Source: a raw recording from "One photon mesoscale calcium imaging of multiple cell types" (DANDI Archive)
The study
The depositors imaged the dorsal cortex of mice expressing GCaMP6 in excitatory neurons (awake and anaesthetised) or in PV, SOM or VIP interneurons (awake), so that cortex-wide activity can be compared across brain states and cell types.

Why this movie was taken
It is one of many recordings in that collection, not chosen for its content. Mouse SLC09 is awake, with GCaMP6 in excitatory neurons; no stimulus or behaviour is recorded. An anaesthetised recording of the same mouse also exists. Both hemispheres are seen from above, front at the top (the picture may be mirrored). Left: 470 nm fluorescence, vessels dark. Right: 470 nm dF/F minus 395 nm reference dF/F, against each pixel's median in the clip, from -2.2% (black) to +2.9% (white); brighter is more calcium. Signals are pooled, without single cells. Each wavelength was taken at 10 Hz; three raw frames are averaged, so frames are 0.3 s apart, from 0 to 59.7 s. The right panel is smoothed, with dim and saturated pixels damped. Motion and bleaching are uncorrected; vessel-shaped changes and flicker outside the brain are residual blood or movement signals. No reliable scale.

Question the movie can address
How does pooled excitatory calcium activity vary over space and time across the dorsal cortex of an awake mouse?

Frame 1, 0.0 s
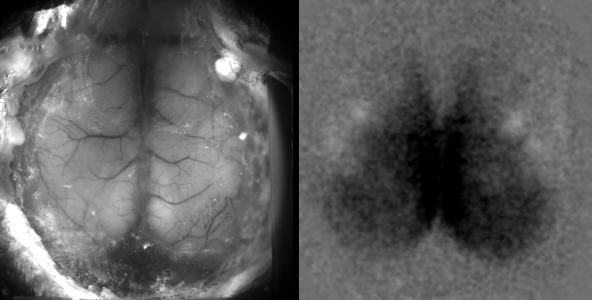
The dorsal cortex is a sheet of connected areas: motor regions toward the front, somatosensory cortex laterally, visual cortex at the back, and retrosplenial cortex flanking the rear midline. Its excitatory neurons carry GCaMP6, which brightens when spikes and synaptic input let calcium in. Each pixel pools many cell bodies, dendrites and axons, probably weighted toward the upper layers. In other work, callosal and long-range cortical axons, thalamic input and arousal-linked neuromodulators coordinate these areas, so awake cortex shows shifting, often bilaterally symmetric activity even without a stimulus. This recording asks how that spontaneous activity is distributed and how it changes over a minute.

The cortex begins in a posterior-medial low. Pooled calcium sits furthest below its own clip median in paired bands beside the midline, probably retrosplenial cortex, and more mildly across posterior, presumably visual, areas. Frontal cortex lies nearer its median, while a small, roughly mirrored patch in each anterolateral hemisphere, probably sensorimotor, is slightly raised. This symmetry suggests that homologous areas share a common state. The low regions are not necessarily silent, only less active than their typical level here, and residual blood-volume signal could deepen the low beside the sagittal sinus.

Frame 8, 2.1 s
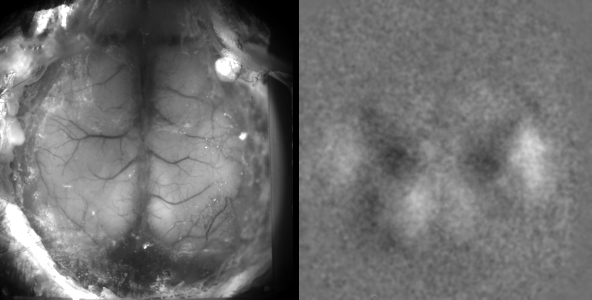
The midline low gives way to a brief retrosplenial activation, then to a pattern split among areas. Between 0.3 and 1.2 s, both retrosplenial cortices swing from far below their median to about 1.5% above it, while more lateral cortex stays low, especially in one hemisphere. That activation fades by 1.8 s. At 2.1 s, paired lateral patches, probably whisker-related somatosensory cortex, rise, much more strongly in one hemisphere, alongside a second posterior-medial rise. Cortex between them, perhaps medial somatosensory or parietal, stays low on both sides.

So the areas do not simply brighten together: each has its own timing, though homologous areas mostly change in step, as callosal or shared subcortical drive could produce. The unequal lateral patches suggest extra drive to one side, perhaps from whisker movement, which was not recorded. Blood probably deepened the opening low, because at 0 s the uncorrected 470 nm fluorescence beside the midline was 3.6% down against 2.2% after correction, and that difference disappeared over the same second. The overshoot at 1.2 s, when little of it remained, is the safer sign of calcium.

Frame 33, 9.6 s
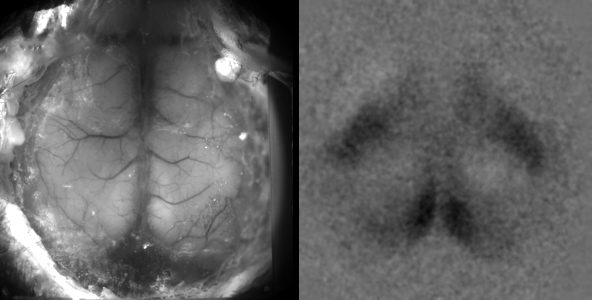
The cortex fires a strong shared posterior-medial activation, then falls into a broad drop and keeps regrouping. At 2.7 s the lateral, probably whisker-related, side bias flips: the area that was weaker at 2.1 s is well above median and its partner below it. By 3.0 s retrosplenial cortex is about 2.3% above median on both sides, with visual, parietal and medial somatosensory cortex also raised. Such symmetry suggests shared thalamic or arousal-linked drive. Retrosplenial cortex drops back by 3.3 s, while medial somatosensory and parietal cortex stay raised and the lateral patches fall below median.

By 4.5 s calcium is low across most frontal and sensorimotor cortex, with part of posterior-medial cortex relatively spared, perhaps because that common drive weakens. Patchy activity returns by 6.0 s. Paired lateral and anterolateral areas rise strongly at 6.9 s as retrosplenial cortex dips, then fall to paired anterolateral lows by 7.5 to 7.8 s. At 8.4 s lateral activity returns, stronger in the hemisphere that was weaker at 2.1 s, so the bias is not fixed.

By 9.6 s retrosplenial and anterolateral sensorimotor cortex are low together, in near-mirror bands, while cortex between them stays near median. At 0 s these regions differed in sign, so their coupling is probably flexible, although blood probably deepens the anterolateral part.

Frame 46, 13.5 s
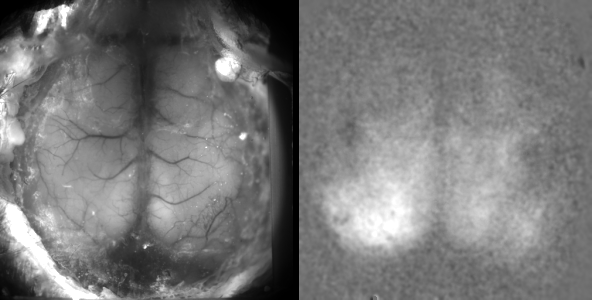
The posterior cortex switches into its strongest visual activation so far, after about three seconds in which sensorimotor cortex was repeatedly low. The retrosplenial low eases by 10.2 s, while the anterolateral low deepens and spreads, reaching about 2% below median on both sides with frontal and parietal cortex also low at 10.5 s. It has shrunk by 10.8 s, and lateral and posterior-medial areas rise briefly at 11.1 s. Retrosplenial cortex then dips on its own at 11.7 s before both sensorimotor regions fall again by 12.3 s, so excitatory drive there drops twice rather than recovering steadily.

At 12.9 s paired lateral patches rise, and one visual area is already raised at 13.2 s. By 13.5 s calcium is high across posterior, probably visual, cortex and extends forward into medial parietal areas, while sensorimotor cortex is only weakly raised in places. Both hemispheres join, but one visual area is about twice as far above median as the other, suggesting a shared drive plus one-sided thalamic or local recurrent excitation. In other work, arousal and movement can raise visual cortical activity; small changes outside the brain hint at movement here, which could also add artefact.

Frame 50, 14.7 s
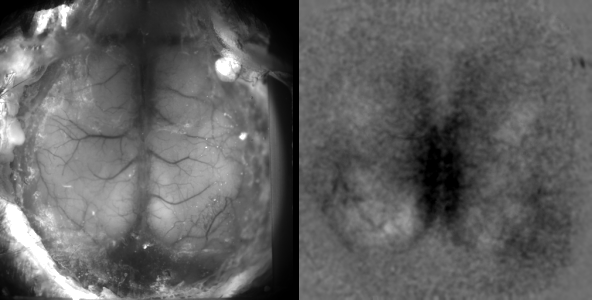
The posterior activation recruits its neighbours and then collapses, medial cortex first. By 13.8 s high calcium extends from visual areas into parietal and probably medial somatosensory cortex on both sides, making the hemispheres far more alike than at 13.5 s. Cortico-cortical and callosal excitation could carry this spread, but shared thalamic drive arriving at staggered times would look similar at 0.3 s sampling. Anterolateral sensorimotor cortex is little recruited and partly dips below median at 14.1 s.

By 14.4 s activity is fading and retrosplenial cortex is already low, while visual and parietal areas remain raised. At 14.7 s retrosplenial cortex is deeply low, with arms reaching into medial frontal cortex. Only weak visual activity persists, mainly in the hemisphere that led. The retrosplenial and medial frontal areas, interconnected in other work, have probably lost excitatory drive together. Blood volume was rising too: at 14.7 s the uncorrected 470 nm fluorescence beside the midline is 4.1% down against 1.6% after correction, and faint vessel-shaped lines appear without a measurable shift of the brain. So lost calcium and added haemoglobin probably overlap.

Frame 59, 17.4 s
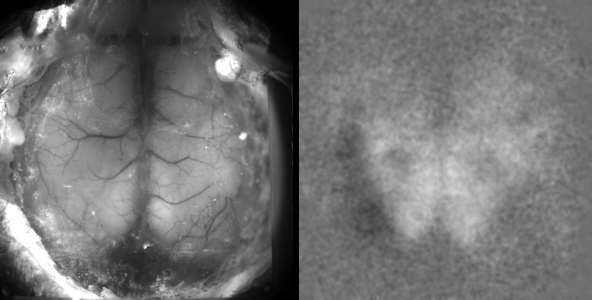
The posterior and medial cortex passes through two lows, then rebounds into a shared activation. At 15.0 s the low reaches its deepest, with retrosplenial cortex at the bottom of the display range and visual cortex now included. Paired anterolateral patches, probably sensorimotor, rise at the same moment, so this is a redistribution of excitation rather than a cortex-wide shutdown. Faint vessel lines, and uncorrected 470 nm fluorescence 5% down beside the midline, mean that added blood exaggerates its depth. Retrosplenial cortex is back at median by 15.6 s.

A second low follows at 15.9 s. It is nearly as deep at first, with lateral cortex strongly active in one hemisphere, and it eases through 16.8 s as blood absorption fades, so lost excitation probably maintains it. It is deepest in the visual cortex that led the 13.5 s activation, perhaps reflecting local adaptation or inhibition, and is more symmetric by 16.8 s.

At 17.1 s a small focus on the midline switches on in both hemispheres, and by 17.4 s retrosplenial, medial visual and parietal cortex are raised, with weaker activity farther forward. Posterior-lateral cortex in the previously leading hemisphere stays low. So rapid bilateral recruitment, probably through shared thalamic or neuromodulatory drive plus recurrent excitation, still leaves regional differences.

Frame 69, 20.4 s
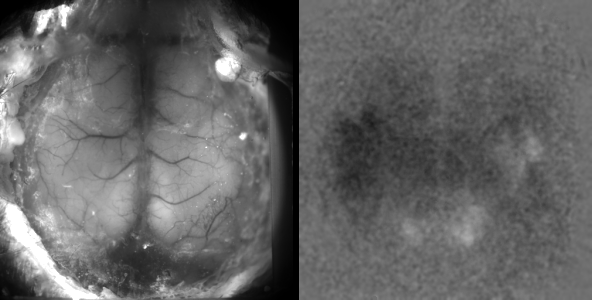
The cortex hands its activity from medial to lateral areas, reactivates posteriorly, then falls into a broad, lopsided low. By 18.0 s the posterior-medial activation has largely faded and paired lateral patches, probably whisker-related somatosensory cortex, are strongly raised in near mirror image. They fade by 18.3 s, and sensorimotor cortex is patchily low on both sides by 18.9 s. At 19.2 s retrosplenial, parietal and visual cortex switch on together, about 1% above median and more strongly in one hemisphere, while paired anterolateral arcs stay low. This is gone 0.3 s later.

The lateral areas then lose their shared timing: one rises modestly at 19.5 s, while the opposite one peaks more strongly at 19.8 s as retrosplenial cortex dips. Callosal coupling evidently does not force them into step; one-sided thalamic or local drive probably adds to it.

By 20.4 s calcium is low across frontal and sensorimotor cortex, deepest in the lateral area that was active at 19.5 s, while the 19.8 s area keeps a small raised focus. Paired posterior-medial patches, probably retrosplenial or medial visual, rise. As at 19.2 s, anterior and posterior-medial networks are opposed, although residual blood signal may deepen the low.

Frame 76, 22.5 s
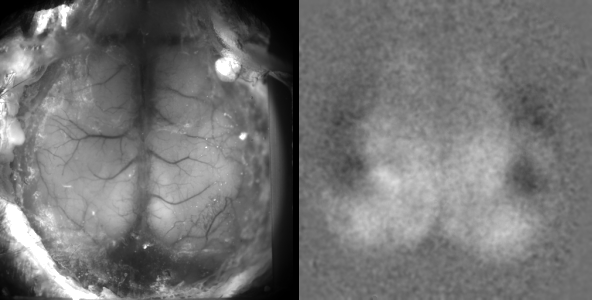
The cortex climbs out of its broad low and passes activity from sensorimotor and retrosplenial areas to visual cortex, then to the medial parietal areas. The low narrows to paired sensorimotor areas at 20.7 s and is nearly gone by 21.0 s. Lateral arcs, probably somatosensory, are raised at 21.6 s. By 21.9 s anterolateral sensorimotor and retrosplenial cortex are high together on both sides, while the cortex between them stays lower, especially in one hemisphere. This is roughly the 9.6 s pattern with its sign reversed, so these separated areas probably share an intermittent drive.

By 22.2 s both visual cortices have switched on, and by 22.5 s activity extends through parietal and medial somatosensory cortex while lateral areas fall below median. The visual-then-forward order recalls 13.5 to 13.8 s, but both hemispheres now join together. Cortico-cortical spread or staggered thalamic drive could explain it, and local inhibition or lost input may quiet the lateral areas.

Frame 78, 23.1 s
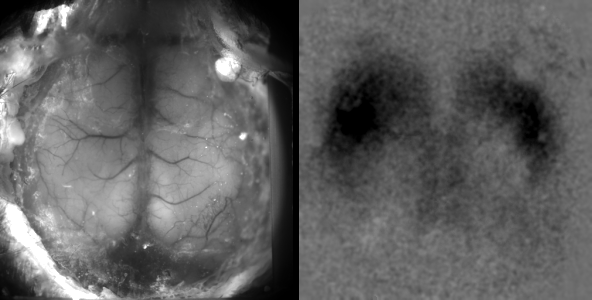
The excitatory network loses its posterior activation within 0.3 s and sinks into a deep sensorimotor low. By 22.8 s visual and parietal cortex have returned to about median, and paired retrosplenial areas have dipped just below it. The lateral, probably somatosensory, lows already present at 22.5 s deepen and then extend forward and medially. By 23.1 s they form near-mirror arcs into frontal, presumably motor, cortex, deepest laterally and at the bottom of the display range mainly in one hemisphere.

Because the lateral decline began while posterior cortex was still active, it is not just the end of that activation. Reduced thalamic drive or stronger local inhibition, passed on through somatosensory-motor connections, could explain the spread. Retrosplenial and sensorimotor cortex again fall together, as at 9.6 s, whereas anterolateral cortex rose after the earlier posterior activation, at 15.0 s. The low does not follow vessels, but diffuse blood contributes strongly: uncorrected 470 nm fluorescence in anterolateral cortex falls by 4.6% against 1.9% after correction. That cortex was active at 21.9 s, about 1.2 s earlier, so a local vessel response would be well timed.

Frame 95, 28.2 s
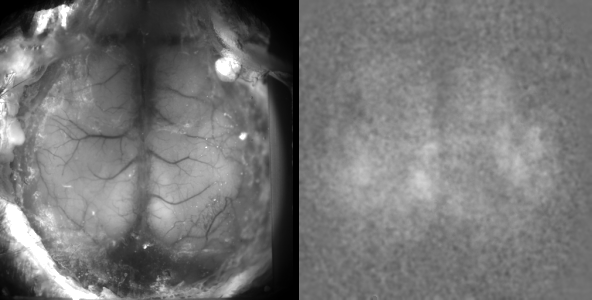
The cortex reaches its broad low, releases it area by area, passes through a quiet interval, then reactivates laterally before medially. At 23.4 s the low is at its deepest across frontal and sensorimotor cortex on both sides and reaches the midline. At 24.0 s sensorimotor cortex is still low but recovering, while paired retrosplenial and medial visual areas have sunk further. Retrosplenial cortex is back at median by 24.3 s, then falls again by 24.9 s, just as one lateral, probably whisker-related, area rebounds well above median beside a much weaker partner. This again points to separate inputs to the two networks, with one-sided thalamic or local drive.

Calcium is nearly uniform and close to median by 26.4 s, apart from faint lateral lows. That is typical activity for this clip, not silence. At 27.0 to 27.3 s both lateral sensorimotor areas are raised while midline retrosplenial and parietal cortex falls. By 28.2 s activity is modestly raised across much of the cortex, with lateral patches on both sides and a medial focus in only one hemisphere. Broad arousal-linked or thalamic drive, shaped by local recurrence, could produce this; homologous midline areas evidently need not rise equally.

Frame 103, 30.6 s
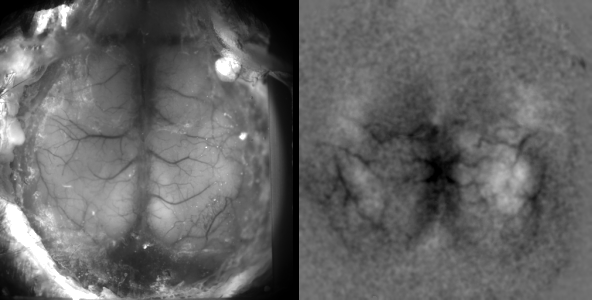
The cortex produces a strong, sustained activation, and the blood vessels probably answer it. By 28.5 s, calcium is high on both sides through visual, parietal and medial somatosensory cortex. At 29.1 s the activity is more sharply bounded, with medial somatosensory or parietal cortex in one hemisphere saturating while frontal, far-lateral and retrosplenial areas fall below median. Shifted edges outside the brain from 29.1 to 30.0 s suggest the mouse moved, so movement-linked sensory and arousal drive may sustain it. Activity weakens at 29.7 s, at the height of the shift, but parietal and visual cortex stay well above median until 30.3 s.

By 30.6 s most of it has gone, although one lateral, probably somatosensory, patch stays high. Dark lines appear along surface vessels from 30.3 s, and the midline sinks into a branching low. The uncorrected 470 nm fluorescence drops below the corrected signal from about 29 s and is over 5% down in parietal cortex by 30.6 s, when the shift has ended. This fits active neurons triggering vessel dilation, whose extra haemoglobin absorbs light; in other work blood follows cortical activity by close to 1 s (PMC4922613). The midline low therefore cannot be read as neuronal silence.

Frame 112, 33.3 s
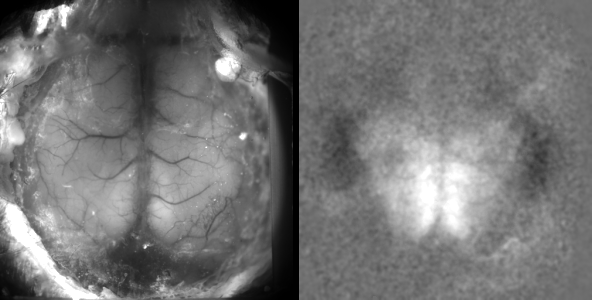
The cortex emerges from its probable vascular response with retrosplenial areas leading, then fires a strong posterior-medial activation. At 31.2 s the low spreads across parietal, visual and somatosensory cortex with vessels still traced, so added haemoglobin probably masks calcium there, although excitatory activity may also have fallen. Frontal and anterolateral cortex escapes it. Retrosplenial cortex starts rising within this low at 31.5 s and is clearly raised on both sides by 31.8 s, suggesting renewed excitation rather than blood clearance alone. Vessel lines have largely gone by 32.4 s.

At 33.0 s sensorimotor and lateral visual areas fall together on both sides without vessel lines, more consistent with a real loss of excitatory drive. By 33.3 s retrosplenial cortex is near the top of the display range and medial visual and parietal areas have joined, while far-lateral, probably somatosensory, cortex stays low. This 0.3 s, near-mirror recruitment is too fast for blood to explain readily; shared thalamic drive amplified by recurrent and callosal excitation is likely.

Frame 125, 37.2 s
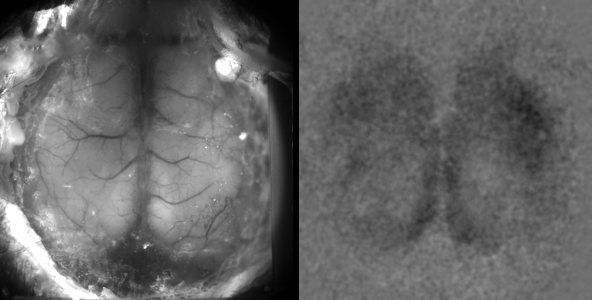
The cortex drops its posterior-medial activation within 0.6 s, then builds a second one that moves outward from the midline. By 33.9 s both retrosplenial areas have swung below median while anterolateral patches rise slightly, and by 34.5 s the low has moved to a band across somatosensory and parietal cortex on both sides. Retrosplenial cortex is already active again by 34.8 to 35.1 s and climbs to about 2% above median by 36.0 s. Lateral cortex is raised in only one hemisphere at 35.4 s, but that area also falls by 36.0 s, giving a paired low.

At 36.3 s paired anterolateral, probably sensorimotor, arcs join while retrosplenial cortex is still high, so the two networks can be active together. At 36.6 s the peak lies in paired parietal or medial visual foci, with weaker activity reaching forward, and retrosplenial cortex has eased but remains raised. Retrosplenial-parietal connections could carry this handover, though staggered thalamic drive would look similar. By 37.2 s frontal, sensorimotor and retrosplenial areas are mildly low together, deepest laterally in one hemisphere. Their corrected calcium is only 0.6 to 0.7% below median while uncorrected fluorescence falls by 2% or more in sensorimotor and parietal cortex, so diffuse blood probably accompanies the lost excitatory drive even without branching vessel lines.

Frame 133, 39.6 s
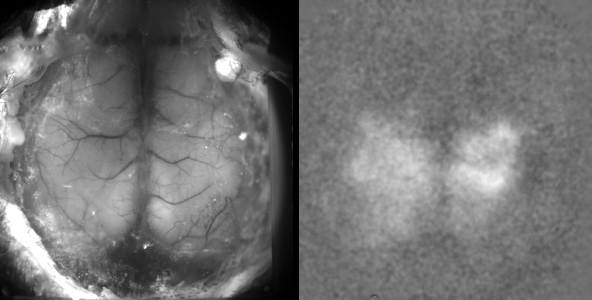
The cortex falls into one of its broadest lows, then recovers from back to front and fires twice. By 37.5 s excitatory activity drops across both frontal and sensorimotor areas, with posterior cortex slightly raised. By 38.1 s the low also covers parietal and visual areas, more deeply in one hemisphere. The midline sinus and a few vessels stay near median rather than darkening as at 30.6 s, and uncorrected fluorescence falls no further than the corrected signal in most areas, so withdrawn thalamic or neuromodulatory drive explains this better than vessel dilation.

Retrosplenial and visual cortex reactivate by 38.4 s while paired lateral sensorimotor foci remain deeply low. At 38.7 s activity enters medial parietal and somatosensory cortex, more in one hemisphere, and by 39.0 s retrosplenial, parietal and medial somatosensory areas are about 1% above median on both sides, consistent with cortico-cortical spread or staggered thalamic input.

This collapses to near median at 39.3 s, with retrosplenial cortex low, and parietal and medial somatosensory areas activate again on both sides within 0.3 s, with the brightest focus in the hemisphere that had lagged at 38.7 s. Retrosplenial cortex was low just before, though active 0.6 s earlier, so whether it must lead such activations is unresolved.

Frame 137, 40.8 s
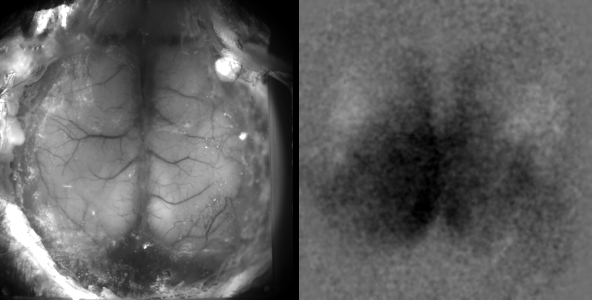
The cortex strengthens its parietal-somatosensory activation for another 0.3 s, then loses it from the midline outward and enters a deep posterior-medial low. At 39.9 s the hemisphere without the brightest focus gains a small lateral focus. By 40.2 s retrosplenial and medial frontal areas have fallen below median, while that focus and the opposite parietal area stay active. By 40.5 s the low reaches parietal and somatosensory cortex, and by 40.8 s it also covers visual areas, with paired anterolateral, probably sensorimotor, patches raised.

This closely repeats 14.4 to 15.0 s, so the handover is probably a recurring network sequence, perhaps withdrawn thalamic drive plus inhibition. Added blood deepens the parietal low about a second after activation, where uncorrected 470 nm fluorescence is 3.8% down against 1.4% after correction, but contributes little beside the retrosplenial midline. The low is deepest in one hemisphere although both had been about equally active in parietal cortex. That hemisphere's visual cortex had been the more active one, so local adaptation or vessel dilation could add to the imbalance there.

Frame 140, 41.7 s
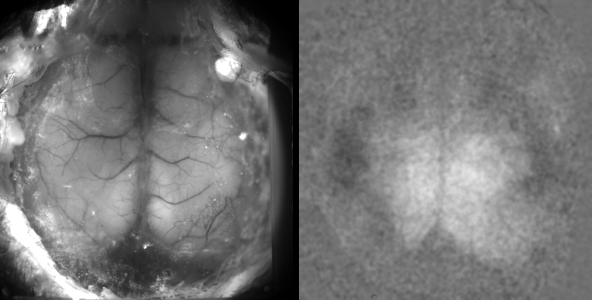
The posterior cortex rebounds from its deep low in two steps, an early retrosplenial rise that fails to hold and then a strong bilateral activation. By 41.1 s retrosplenial and adjoining medial visual cortex have swung from far below to modestly above median. Anterolateral sensorimotor patches stay raised, with low bands between these two active zones on both sides. At 41.4 s the midline rise has faded, and one hemisphere's parietal and visual cortex is low while its partner is only mildly so.

By 41.7 s retrosplenial, medial visual and parietal areas are high together on both sides, reaching farther into visual cortex in the hemisphere that had been less depressed, while far-lateral cortex dips. Recruiting both sides within 0.3 s despite unequal starting states suggests shared thalamic or neuromodulatory drive amplified by recurrent and callosal excitation. Blood absorption in parietal cortex, strong at 40.8 s, had largely cleared by 41.4 s, so part of that recovery is vascular; beside the retrosplenial midline it had been small, so the retrosplenial low was probably mostly lost excitation. The same low-then-rebound order took over two seconds after 15.0 s, so its timing is flexible.

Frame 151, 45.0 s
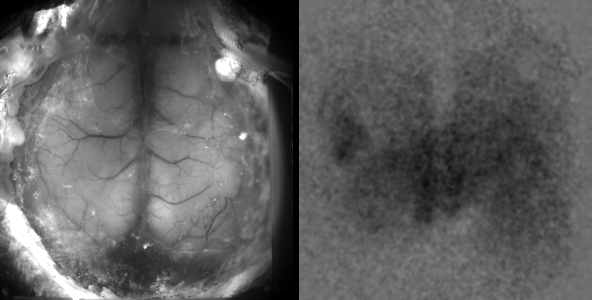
The cortex alternates between medial and lateral activity, briefly recruits nearly all its areas together, then falls into a broad low. By 42.3 s the posterior-medial activation has gone and paired anterolateral, probably sensorimotor, bands are raised. The relation reverses by 42.9 s: retrosplenial and medial visual cortex rise while sensorimotor cortex drops, and at 43.2 s both changes are stronger and nearly mirror-symmetric.

By 43.8 s the sensorimotor lows have lifted and calcium is raised through visual, somatosensory and, weakly, frontal cortex, with a strong lateral focus in one hemisphere. A shared arousal-linked or thalamic drive probably overrides the medial-lateral opposition, which is therefore not fixed. By 44.1 s the activity is again near mirror-symmetric, with its peak in paired medial somatosensory or parietal foci, and that lateral focus has already dropped below median.

At 44.4 s most of this has faded and retrosplenial cortex is low. By 45.0 s the low spans both hemispheres, deepest near the retrosplenial-parietal midline, sparing the frontal midline. No branching vessel lines appear, but uncorrected 470 nm fluorescence falls about twice as far as the corrected signal in parietal cortex, so diffuse blood, about a second after the broad activation, probably adds to lost excitatory drive.

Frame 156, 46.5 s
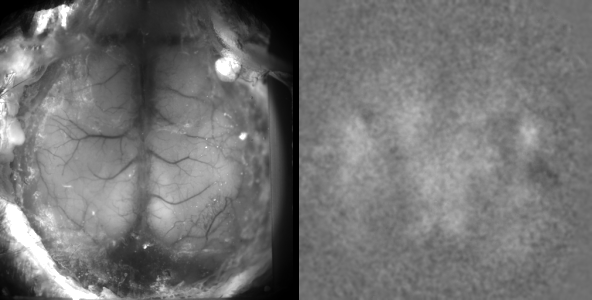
The excitatory network breaks its broad low by activating paired sensory areas, settles near median, then rises gently across much of the cortex. At 45.3 s the low shifts from the retrosplenial-parietal midline to lateral sensorimotor cortex, deeper in one hemisphere. By 45.6 s part of that lateral cortex has flipped above median on both sides, together with paired posterior-lateral, probably visual, areas. Retrosplenial, parietal and anterolateral cortex forms a continuous V-shaped low between them.

Near-mirror recruitment within 0.3 s is too fast for blood clearance. It probably reflects sensory thalamic drive reaching somatosensory and visual cortex together, while midline association areas lack input or are inhibited. Visual cortex can therefore activate without retrosplenial cortex.

The four foci largely fade by 45.9 s, leaving anterolateral lows. Calcium is mostly near median at 46.2 s. By 46.5 s retrosplenial, medial frontal and lateral areas are modestly raised, suggesting weak shared arousal or thalamic drive, but a small lateral area in one hemisphere stays low.

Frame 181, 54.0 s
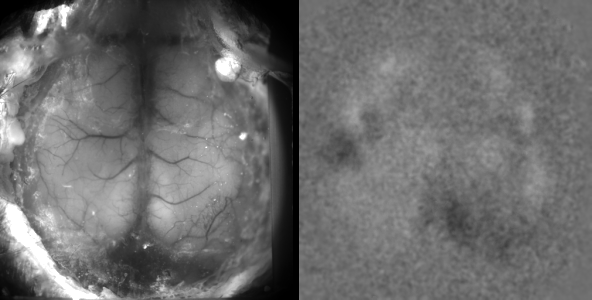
The cortex alternates between bilateral patterns and lopsided ones. At 47.7 s paired anterolateral, probably sensorimotor, areas and posterior-medial foci are active, while the lateral or parietal cortex between them is low on both sides. At 48.6 s retrosplenial and visual cortex activate strongly on both sides, and posterior activity persists through 49.2 s with anterolateral lows, repeating the anterior-posterior opposition. Lateral, probably somatosensory, cortex is active at 50.4 s, more strongly in one hemisphere. Both far-lateral areas are low at 51.0 s, when visual activity is one-sided. The favoured lateral area is active again at 51.6 s while retrosplenial cortex falls in near mirror image.

At 52.8 s the same lateral area is active against a low partner, and posterior-medial activity is strongest in the opposite hemisphere. By 53.1 s both hemispheres join: retrosplenial and visual cortex are high on both sides, and at 53.7 s paired anterolateral arcs rise while both far-lateral areas dip. By 54.0 s the formerly favoured lateral area and the opposite posterior-medial cortex are the lowest. Local adaptation, inhibition or lost one-sided thalamic drive could produce this, and local vessel dilation could add, though no branching vessel lines appear. Retrosplenial and medial visual lows can thus be nearly one-sided as well as shared.

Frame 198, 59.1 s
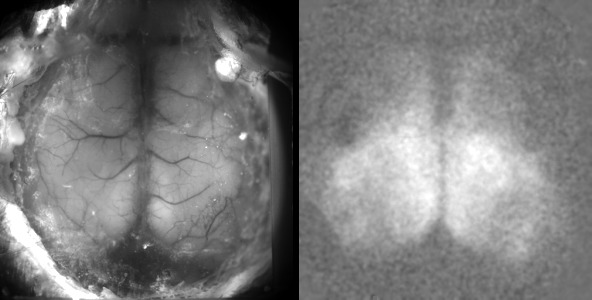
The cortex regains bilateral order, passes through a midline-outward low, and builds the broadest strong posterior activation noted so far. At 54.9 s parietal and medial somatosensory areas are active on both sides against paired anterolateral, probably sensorimotor, lows. By 55.8 s that activity is fading and retrosplenial cortex has dipped.

The low deepens along the midline at 56.4 s, then covers parietal, somatosensory and medial frontal cortex by 57.3 s, with anterolateral patches raised. Faint vessel lines at 56.4 s, with uncorrected 470 nm fluorescence 3% or more down at the midline and in parietal cortex, show that blood contributes. Retrosplenial cortex recovers first and is slightly raised at 58.2 s, while lateral parietal and visual areas remain low. At 58.5 to 58.8 s it surges to nearly 3% above median on both sides, its strongest activation so far, while lateral cortex is still low and then near median.

By 59.1 s activity has spread from there: retrosplenial, visual, parietal and medial somatosensory cortex are high in near mirror image, with weaker medial frontal activity. The sagittal sinus stays darker between them, as expected if neurons carry the signal. Retrosplenial cortex leading suggests outward cortico-cortical recruitment, or shared thalamic or arousal drive arriving there first. The order resembles 40.8 to 41.7 s, so low-then-rebound probably recurs.

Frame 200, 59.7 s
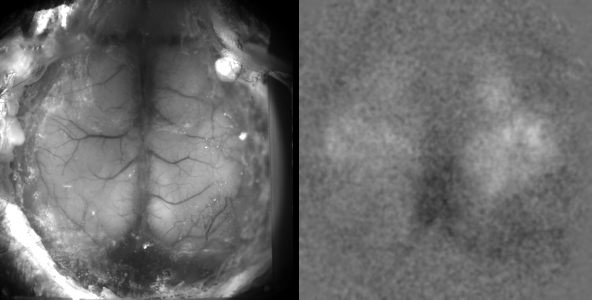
The cortex ends its broad activation from the back of the midline outward, and the activity that remains retreats to lateral sensory areas. By 59.4 s both retrosplenial cortices have swung from high to below median and visual activity has mostly gone, while parietal, somatosensory and, weakly, medial frontal areas stay raised. By 59.7 s the retrosplenial low is deeper and reaches forward. Activity persists in lateral, probably somatosensory, cortex, more strongly in one hemisphere, which also keeps a small frontal focus although its visual cortex is now low.

A drop within 0.3 s, without branching vessel lines, favours lost excitatory drive over vessel dilation. Retrosplenial cortex also fell early at 14.4 and 40.2 s, so the order recurs, perhaps because shared drive ends or inhibition builds there first, while one-sided thalamic or recurrent input prolongs somatosensory firing. Over this minute, awake excitatory activity has thus alternated between shared bilateral patterns and regional, often lopsided ones, within fractions of a second.

